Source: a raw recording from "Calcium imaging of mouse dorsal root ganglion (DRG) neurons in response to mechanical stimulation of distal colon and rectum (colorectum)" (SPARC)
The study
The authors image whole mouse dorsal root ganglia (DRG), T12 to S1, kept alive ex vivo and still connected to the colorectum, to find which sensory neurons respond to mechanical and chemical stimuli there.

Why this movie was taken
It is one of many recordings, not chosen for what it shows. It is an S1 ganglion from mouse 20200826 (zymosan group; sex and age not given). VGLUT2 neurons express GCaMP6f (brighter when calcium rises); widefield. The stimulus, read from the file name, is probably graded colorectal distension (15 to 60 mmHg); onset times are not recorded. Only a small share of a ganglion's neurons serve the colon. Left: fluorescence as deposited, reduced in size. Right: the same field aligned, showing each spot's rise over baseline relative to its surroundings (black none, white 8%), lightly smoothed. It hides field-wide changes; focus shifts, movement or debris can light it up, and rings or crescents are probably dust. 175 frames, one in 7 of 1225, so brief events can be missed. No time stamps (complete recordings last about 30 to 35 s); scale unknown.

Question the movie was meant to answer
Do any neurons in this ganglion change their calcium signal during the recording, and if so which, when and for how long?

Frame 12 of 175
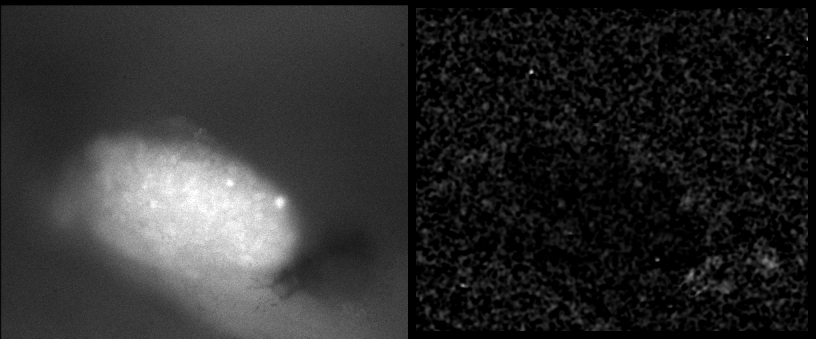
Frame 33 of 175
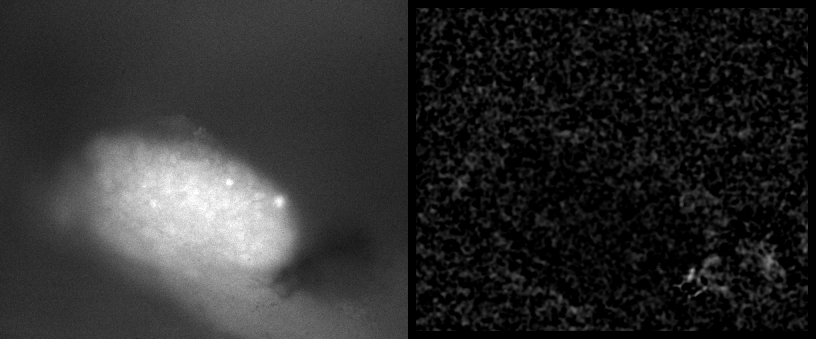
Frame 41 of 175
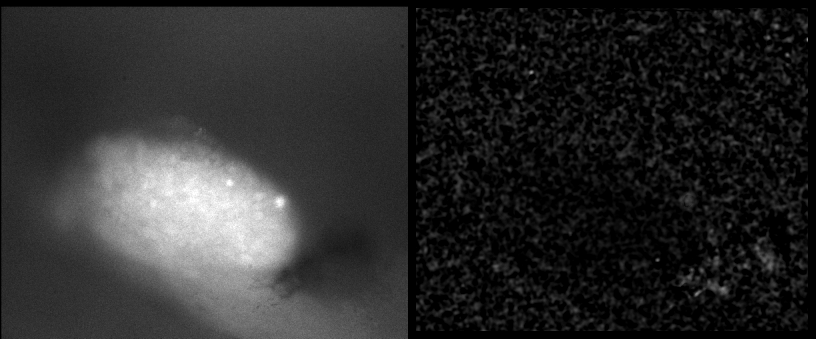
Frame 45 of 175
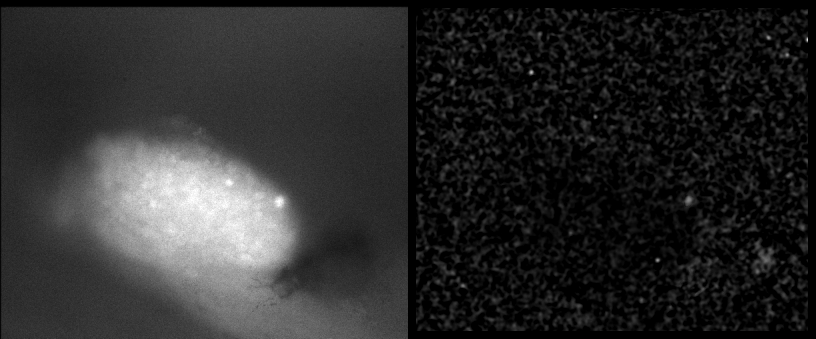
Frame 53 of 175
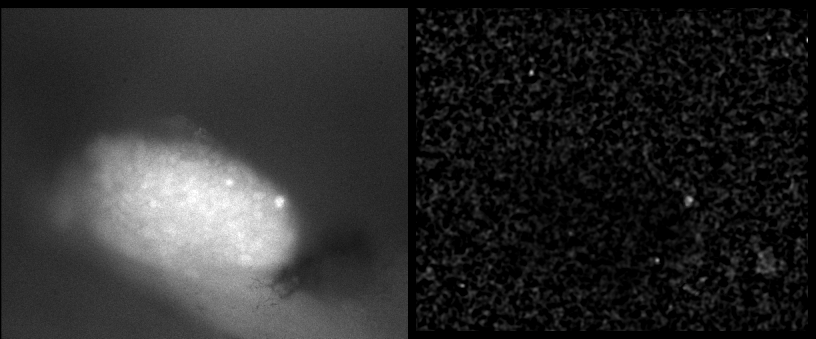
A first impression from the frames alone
The whole ganglion is displaced in four regular, growing steps that could serve as a built-in stimulus clock. Seen: tissue shifts relative to fixed camera specks near frames 7 to 31, 40 to 64, 73 to 97 and 105 to 130, by about half, three quarters, one and one and a half soma widths, and no fifth step follows. The onsets are 32 to 33 frames apart and each hold lasts about 24 to 25 frames. Known: a published protocol steps distension through 15, 30, 45 and 60 mmHg in 5 s steps (PMC6513768). Inference: the colon is probably pulling on its nerve. Missing onset times could then be recovered from motion in recordings like this one, and the ganglion may receive traction that itself affects axons or somata.

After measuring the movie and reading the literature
Ganglion jerks with each presumed colon distension pulse
The sensory ganglion shifts four times by growing amounts and springs back each time, most likely because each presumed inflation of the attached colon tugs on it; the authors already describe and correct such movement, and it marks the likely stimulus times in two of the three ganglia checked.

No pressure log or detached-colon control exists, so the cause of this movement is inferred, and one of three distended ganglia does not show it. With that said, the S1 ganglion in this recording does move, four times, each more than the last. The evidence is a black border and camera specks that shift while the ganglion stays still: the deposited file has evidently been aligned. Ganglion texture wanders under 1.5 pixels while the border opens to 16, and four usable specks give the same displacements. Undoing the alignment, tissue moved up and slightly left in frames 8-31, 41-64, 74-97 and 106-129, by about 5.7, 8.0, 10.3 and 15.5 pixels, with onsets 32-33 frames apart and 24-frame holds. The first reader's timing is right, but these are separate pulses, not a staircase. Keeping one frame in seven cannot create such long pulses.

The likely cause is inflation of the attached colon; the published protocol has four pressures in 5-second steps. I tested a clock of fixed spacing and hold against shuffled movement. It fits this ganglion in both its movies (r = 0.967, p = 0.0005) and T12 of another mouse (r = 0.872, p = 0.0005), where the movement is below half a pixel. It fails in T13 of a third mouse (p = 0.92) and is absent in two of two shear recordings (p = 0.24 and 0.11). The spacing was taken from the S1 and T12 fits, so only the shuffling and the other movies are independent checks. The second movie of this ganglion is probably another run rather than a simultaneous plane: dust coincides while the ganglion is displaced, and the pulse ratios differ. I put stimulus-locked mechanical displacement here at about 88%; whether the pull travels along the nerve, bath or cannula cannot be told.

That traction affects neurons gains no support. Mean ganglion fluorescence does not follow displacement (r = 0.12). The bright edge cell does in one movie (r = 0.69) but not the other (r = 0.0), in clipped pixels and while sharpness changes. Responses locked to these pulses may therefore be movement or focus.

The phenomenon is in the source paper, PMC7991386, the nearest work I opened: ganglia usually move over 30 micrometres in distension or shear, and Figure 3C, by caption, plots shifts through a distension protocol (not viewable). What I did not find, in the passages read or in searches, is use of the displacement to recover stimulus times or its growth from pulse to pulse. That is a practical aid for reusing some of these files, strong in one ganglion, faint in a second and failing in a third, rather than new biology.

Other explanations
1. Colon distension coupled through bath, chamber or cannula rather than nerve tension: not separable; about 35% within the best explanation. Amplitude differs over 30-fold between S1 and T12 (scales unknown).
2. Stage, focus-motor or camera movement: about 6%. Specks fixed to the optics show tissue moving relative to them, but a programmed stage move would do that too; creep and slow recovery argue against it.
3. Registration artefact: about 2%. Tissue stays fixed and specks move with the border.
4. Colon muscle contraction: about 3%. Equal holds and the same timing in another mouse argue against it; the related protocol's bath contained nifedipine.
5. Brightness change mistaken for movement: about 1%; border geometry does not depend on brightness. Conversely, the edge cell follows offset in Lyr2 (r = 0.69) but not Lyr1 (r = 0.0), with clipped pixels, so its apparent response is confounded.

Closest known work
Nearest: PMC7991386 (opened, passages): same preparation, stimulus and displacement, plotted and corrected. Left as new: only the pulse-by-pulse measurement in these files, in 2 of 3 distended ganglia, and using it to recover missing stimulus times.
PMC6513768 (opened, passages): same 5 s steps; says DRG translation must stay within a few microns and uses automated valves. No displacement trace found in the passages read.
PMC3413544 (abstract opening only): pulling cadaver pelvic organs moves fascia around the inferior hypogastric plexus; no ganglion imaging.
PMC4569744 (abstract opening only): deformation activates cultured myenteric neurites and somata; not DRG.

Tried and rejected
A check split portrait movies left/right though panels are stacked; discarded and redone. My first reading of Lyr1 as the simultaneous second plane rested on r = 0.994, which shared timing alone can give; a check counts against it, so it was dropped. A linear pressure calibration (r = 0.977, 0.973) was not claimed: four points, assumed pressures, and the fourth pulse exceeds an even step. Conversion to microns was rejected: scale unknown. Traction-evoked calcium: whole-ganglion mean versus offset r = 0.12 in both movies, which does not exclude responses in single cells. Residual tissue movement of up to about 1 px remains after alignment. Searches found nothing closer.

